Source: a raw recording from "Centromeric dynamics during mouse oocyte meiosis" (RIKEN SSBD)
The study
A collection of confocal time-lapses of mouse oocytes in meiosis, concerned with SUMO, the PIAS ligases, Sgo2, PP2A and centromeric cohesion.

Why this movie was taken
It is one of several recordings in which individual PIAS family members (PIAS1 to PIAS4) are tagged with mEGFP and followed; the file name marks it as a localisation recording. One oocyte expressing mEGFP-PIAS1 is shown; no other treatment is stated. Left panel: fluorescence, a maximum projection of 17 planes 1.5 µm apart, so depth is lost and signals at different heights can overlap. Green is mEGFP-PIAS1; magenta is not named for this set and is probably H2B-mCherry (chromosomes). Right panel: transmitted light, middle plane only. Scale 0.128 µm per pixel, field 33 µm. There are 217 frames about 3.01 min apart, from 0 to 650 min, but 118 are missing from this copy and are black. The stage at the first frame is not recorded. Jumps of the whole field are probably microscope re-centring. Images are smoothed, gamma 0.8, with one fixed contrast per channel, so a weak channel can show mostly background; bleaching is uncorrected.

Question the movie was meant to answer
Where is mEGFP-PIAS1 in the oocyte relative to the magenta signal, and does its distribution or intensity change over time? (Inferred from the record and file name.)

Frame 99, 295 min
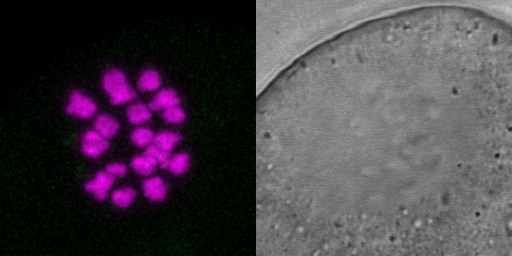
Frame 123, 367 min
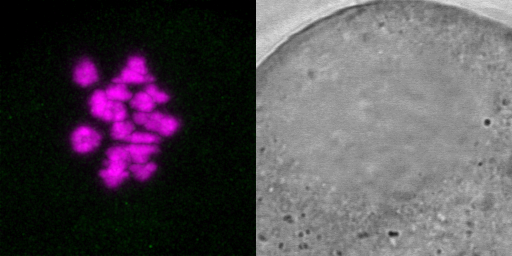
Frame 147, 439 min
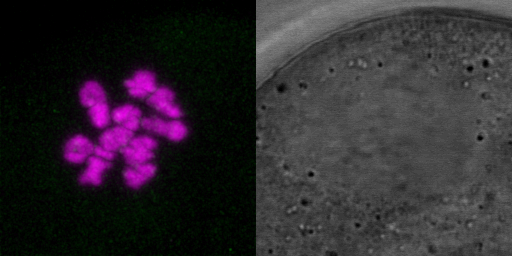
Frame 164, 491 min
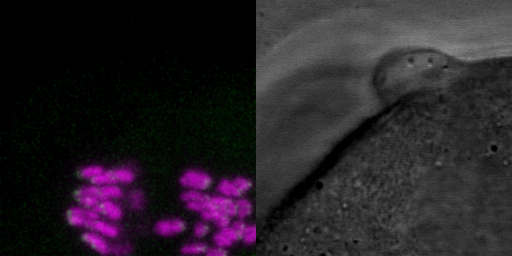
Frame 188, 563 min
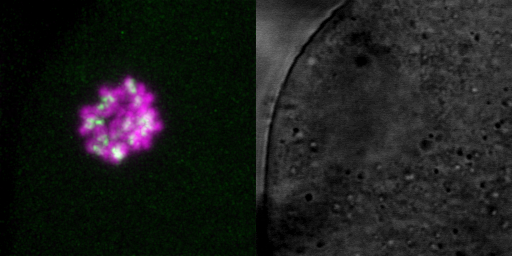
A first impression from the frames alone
PIAS1 returns to chromosomes as foci before homologues separate, after hours of no detectable enrichment. Seen: mEGFP-PIAS1 shows no reliable chromosomal enrichment from about 66 to 400 min. Weak foci exceed background from about 409 min, are numerous by 473 min, and mark both sets at 491 min, displaced poleward. Homologues separate only between 479 and 491 min. Established: mouse chromosomes are telocentric and centromeres lead at anaphase, so poleward foci fit centromeres. Inference: a SUMO ligase may load at centromeres in time to act before or during protection of sister cohesion. Caveat: the early rise is weak and uneven, being hard to see at 445 min after 439 min, and fusion-protein expression may be rising.

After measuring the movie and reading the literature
PIAS1 gathers at centromere-like spots before homologues separate
In two of four mouse oocytes filmed, a fluorescently tagged SUMO enzyme (PIAS1) built up as dots on the chromosomes late in the first meiotic division before the paired chromosomes separated, while in the other two no such dots could be detected beforehand.

What could not be tested comes first. There is no centromere marker, no endogenous staining, no raw stacks and no readable source paper. Of four oocytes expressing mEGFP-PIAS1, two show foci before homologues separate and two do not.

In L5, PIAS1 fills the nucleus and chromatin at first and is lost from chromosomes within about half an hour around nuclear breakdown. For hours afterwards any foci lie below about 2-3 times cytoplasm, the limit set by adding artificial spots; a few isolated frames (87, 97, 109) show weak excess, so the interval may not be silent. From about 409 min foci return: chromosome-to-ring excess goes from 1.17 to 1.79, 3.04 and 5.25 by 479 min, and foci from 1.6 to 44 against fewer than one in control area. Homologues are together at 479 min and apart at 491 min, with foci 1.0-1.1 um poleward of each set's centre. The observation is confirmed.

L7 shows foci from about frame 155 that reach over 10 times cytoplasm, with no separation in the frames viewed up to the end. They cap pole-facing bivalent ends, where telocentric mouse centromeres lie: established knowledge plus inference. In this oocyte separation was not needed; why it did not divide is unknown. L7 also carries foci briefly in early prometaphase, against a purely late arrival.

L13 speaks against generality: discrete foci exceed control only after the sets are apart, and its earlier diffuse rise is central, not poleward. L11 shows none. Both are insensitive, so they do not exclude dim foci.

Could processing produce it? Maximum projection inflates noise and can place out-of-plane spots over chromosomes, but the ring is projected identically and stays flat, and rim-peaked signal in L7 is not what projecting uniform arm label gives. Averaging was used only for profiles; foci are visible in single frames. Display offset makes ratios to cytoplasm approximate; the focal excess is a difference and is not affected. Missing frames blur onset and anaphase by minutes. Expression rises less (at most x1.6 after the largest plausible offset) than focal signal (x2.8).

Seen: timing and position. Untested: cause, centromere identity, and any action on Sgo2 or cohesion. The nearest paper opened, on worm oocytes (PMC5222697), has a PIAS ligase on bivalents before anaphase, but between homologues. Ding et al. 2018, probably the source, is cited for PIAS at oocyte centromeres and post-anaphase cohesion, and this movie is probably its Fig. 1B. What may remain new is only the early onset, in two oocytes.

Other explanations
1. Rising expression of the fusion (about 20%). For: cytoplasmic green rises in L5 and L7. Against: L5 x1.4 v focal x2.8; L7 frames 157-214, x1.4 v x6.4 (111 to 709). An unknown display offset cannot rescue it: subtracting the lowest L5 cytoplasm value (4.1, frame 23) gives at most x1.6. Constant affinity is disfavoured; cooperative or overexpression-driven loading is not.
2. Detection threshold, foci always present but dim (about 15%). For: spots at or below 2x are invisible, and a few early L5 frames show weak excess (frames 87-111). Against: contrast still rises to about 4.5x, and L7 foci are seen, lost and regained.
3. Recruitment is mainly an anaphase/telophase event and the earlier foci are its beginning (about 35%; partly compatible with the main reading). For: in L5 contrast goes from 5x at frame 160 to 19-24x at 181-192; L13 is post-anaphase only. Against: L7.
4. L7 is an unhealthy or arrested oocyte (about 15-20% for L7 alone). Against: L5 divides and shows the same. This would leave only 1 oocyte.
5. Bleed-through, focus, plate compaction or projection (under 5%): no red-green correlation, flat ring, rim-peaked profile in L7.

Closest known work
Nearest result: Ding et al. 2018, not opened (no open copy found). Same protein and, very probably, same movies. Known through citing papers: PIAS at oocyte centromeres, role after anaphase I. Possibly left as new: onset before separation in 2 of 4 oocytes, and its continuation without separation in L7.
Nearest paper opened (passages only): PMC5222697, C. elegans oocytes. Same: a PIAS-family ligase (GEI-17) on bivalents before anaphase I. Differs: it sits between homologues, loads around nuclear envelope breakdown and fades by late anaphase; here the signal is pole-facing and grows into anaphase.
PMC8094117 (opened, passages): states PIAS centromere localisation in oocytes is known; its own work is yeast Siz1/Siz2 and Sgo1.
PMC12436617 (opened, passages): cites Ding on post-anaphase SUMO/PIAS; no PIAS localisation in the passages read.
PMC9194678 (opened, passages): SUMO at pericentromeric heterochromatin in mouse oocytes; no PIAS passage returned.
PMC10172491 (opened, passages): review of SUMO at centromeres; nothing on PIAS1 timing in oocytes in the passages read.
PMC6679583, PMC1762334: abstracts only. PMC1150894: not available.

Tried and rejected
Raw green mean in a fixed red mask: replaced by the ring-normalised measure. L13 and L11 as proof of absence: rejected, since added spots at or below 2x (L13) or 3x (L11) are largely missed. Spindle-axis profile in L5 before anaphase: centre-high (2.61) and uninformative, because the mask axis need not be the spindle axis there; the poleward claim in L5 rests on frames 164-165 only. L13 profile before anaphase: also centre-high, against rim foci. PIAS4 as a negative control: unsuitable, as it stays on chromosomes. Ten searches found no open copy of the source.

